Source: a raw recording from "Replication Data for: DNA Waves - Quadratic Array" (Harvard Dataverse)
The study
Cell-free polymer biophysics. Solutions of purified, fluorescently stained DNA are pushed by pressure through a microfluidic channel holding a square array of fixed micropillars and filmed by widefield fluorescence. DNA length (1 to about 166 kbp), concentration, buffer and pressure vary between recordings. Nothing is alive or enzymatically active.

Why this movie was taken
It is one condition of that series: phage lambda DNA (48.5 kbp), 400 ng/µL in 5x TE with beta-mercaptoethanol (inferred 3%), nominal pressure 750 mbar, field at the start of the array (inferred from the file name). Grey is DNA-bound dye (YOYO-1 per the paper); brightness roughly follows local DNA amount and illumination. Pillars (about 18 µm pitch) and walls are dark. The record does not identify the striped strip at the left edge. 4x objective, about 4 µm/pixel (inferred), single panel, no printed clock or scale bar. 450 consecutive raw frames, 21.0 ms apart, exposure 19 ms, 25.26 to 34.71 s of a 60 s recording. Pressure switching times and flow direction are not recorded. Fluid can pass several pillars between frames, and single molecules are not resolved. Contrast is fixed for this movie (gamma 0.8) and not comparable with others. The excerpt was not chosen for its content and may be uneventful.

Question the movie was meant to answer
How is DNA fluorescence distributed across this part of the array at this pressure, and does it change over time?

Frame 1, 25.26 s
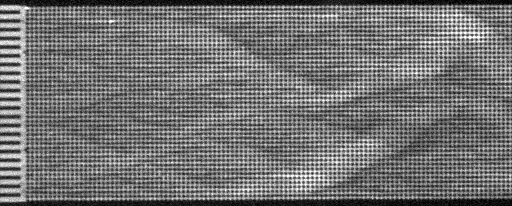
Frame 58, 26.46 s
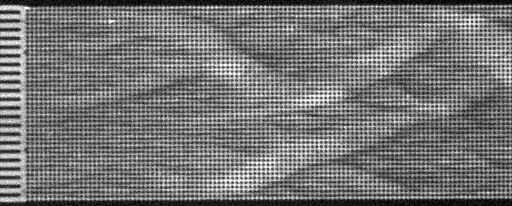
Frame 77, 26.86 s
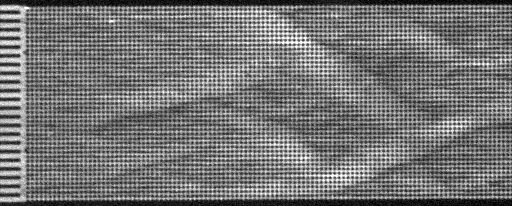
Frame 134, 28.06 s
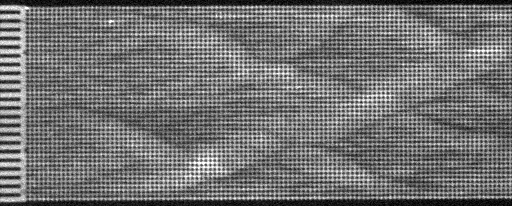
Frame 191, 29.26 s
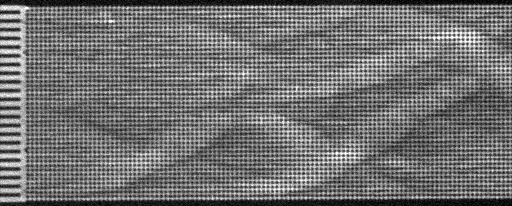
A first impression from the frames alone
Crests have a sharp downstream edge and a diffuse tail, which a simple traffic-jam reading does not predict. Seen: most DNA-rich crests end abruptly against a DNA-poor lane on the side they are moving toward, and fade gradually behind. The notes estimate, from an assumed pressure scaling, that fluid runs about twice as fast as the crests and compare a crest to a traffic jam. Established: in the classic jam, where carriers are faster than the wave, the abrupt edge is upstream and the release edge is spread out. Inference: the observed polarity is the reverse. Either DNA enters crests gradually and is released abruptly at the front (for example by collapse of loaded vortices), or denser solution travels faster and the wave is not outrun by the fluid. Front polarity could therefore discriminate between mechanisms.

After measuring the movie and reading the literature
DNA waves have steeper fronts than tails
In this recording, 45 of 47 separate bands of concentrated DNA travelling through a forest of tiny pillars were steeper on the side they move toward than on the side they leave behind, but only by about 1.2 to 1.4 times, and the cause is untested.

The tests that would decide the mechanism, tracer velocities in the same recording and pillar-scale imaging, could not be run. What follows establishes a shape, not its cause.

The reader saw DNA-rich crests cut off on the side they move toward. Counted as separate events, the downstream side is the steeper in 45 of 47 crests here, on both slants, and in 50 of 67 in the 1000 mbar movie, against 46 of 90 in a randomised surrogate. Gradients measured without picking crests agree, the transverse direction shows nothing, and synthetic waves of known polarity are read correctly. The 250 and 25 mbar movies, without waves, show no asymmetry.

The effect is milder than described. The median front-to-tail steepness ratio is 1.2-1.4, only about two thirds of individual sections show it, and the averaged crest is nearly symmetric. Much of it lies in the dark lanes: deeper ahead of a crest, and 1.6 times steeper where they meet the next one. Asymmetry is absent just inside the array, but at matched wave amplitude it does not grow with distance; strong patches are lopsided, weak ones are not.

Smoothing, mean removal and display gamma do not produce it: the sign survives every variant tried. Each movie is a 9.5 s excerpt at 750 and 1000 mbar, and sample independence is unknown, so nothing wider is claimed.

The reader's inference is weaker than the observation. That fluid runs twice as fast is an assumption; no faster pattern was found, and brightness is not a tracer. Faster carriers do not by themselves dictate a sharp upstream edge: that needs a concave flux law. Convex laws or saturable retention allow the observed polarity (established theory). So the road-traffic form is disfavoured, but there is no paradox. 'Denser travels faster' is not supported: bright parts do not run ahead, and at 1000 mbar are slightly slower. Abrupt release at the front could hold only for fluid overtaking the crest; at a fixed place the order is abrupt rise, then slow fall.

My best account, about 40% and inferred, is quick loading of pillar-associated DNA at the front and slow unloading behind. Triggered vortex collapse (30%) and band geometry (15%) remain open. The nearest paper opened, PMC10603618, reports 'fairly abrupt accumulation' of DNA in vortices among triangular pillars; what is left is the counted, sized asymmetry for circular pillars. The source paper was not readable and may show it.

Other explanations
(1) Triggered vortex collapse at the front with slow rebuilding, its shape set by local kinetics. For: vortices vanish just before a wave in triangular pillars; no brightness-dependent speed. Against: unresolved here. About 30%.
(2) Geometry: crossing slants and depleted wedges ahead of crests. For: deeper troughs ahead, near-symmetric mean crest, lopsidedness mainly in dark lanes. Against: both slants agree, 23 of 24 and 22 of 23. About 15%.
(3) Denser solution simply travels faster. Against: quintile speeds, dim to bright, 4.49, 4.28, 4.19, 4.27, 4.43 px/frame at 750 mbar and 6.22 to 5.71 at 1000 mbar; no steepening with distance at matched amplitude. About 8%.
(4) Processing artefact. Against: same sign with or without gamma inversion, with division, subtraction or no mean removal, and at smoothing 2-8 px (-0.28 to -0.78). Under 3%.
(5) Classic concave-flux traffic jam (sharp upstream edge): disfavoured by polarity.

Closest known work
Nearest: PMC10603618 (opened): triangular pillars; flatwise waves come with 'fairly abrupt accumulation of DNA in the vortices', pointwise waves with a gradual shift. Same: abrupt arrival at a fixed place. Left as new: a count and size of front/tail asymmetry for device-scale waves among circular pillars (two pressures), and its dependence on amplitude.
PMC10893274 (opened): same kind of quadratic array and lambda DNA at 400 ug/mL; about 50 rows for waves to form; vortex accumulation and shedding. No front polarity in the passages read.
PMC9611613 (opened): concentration instabilities of long DNA in displacement arrays; no crest profile in the passages read.
Searches on self-sharpening or asymmetric fronts found nothing closer in titles and openings. Self-sharpening with tails is textbook knowledge, not looked up.

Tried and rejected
Claim that asymmetry builds with distance travelled: withdrawn, since matched-amplitude patches show no such growth. Within the 1000 mbar mid-array movie it is also flat along x (-0.54 to -0.73). Speed rising with brightness: not found. Wide asymmetry of the bright core: not found. Crest normal chosen by energy gave streaks at ±85 deg and little asymmetry; redone at crest angles. Spectral search for anything faster than the crests: none above 5-6 px/frame, which does not measure fluid. One run returned no output and was repeated.

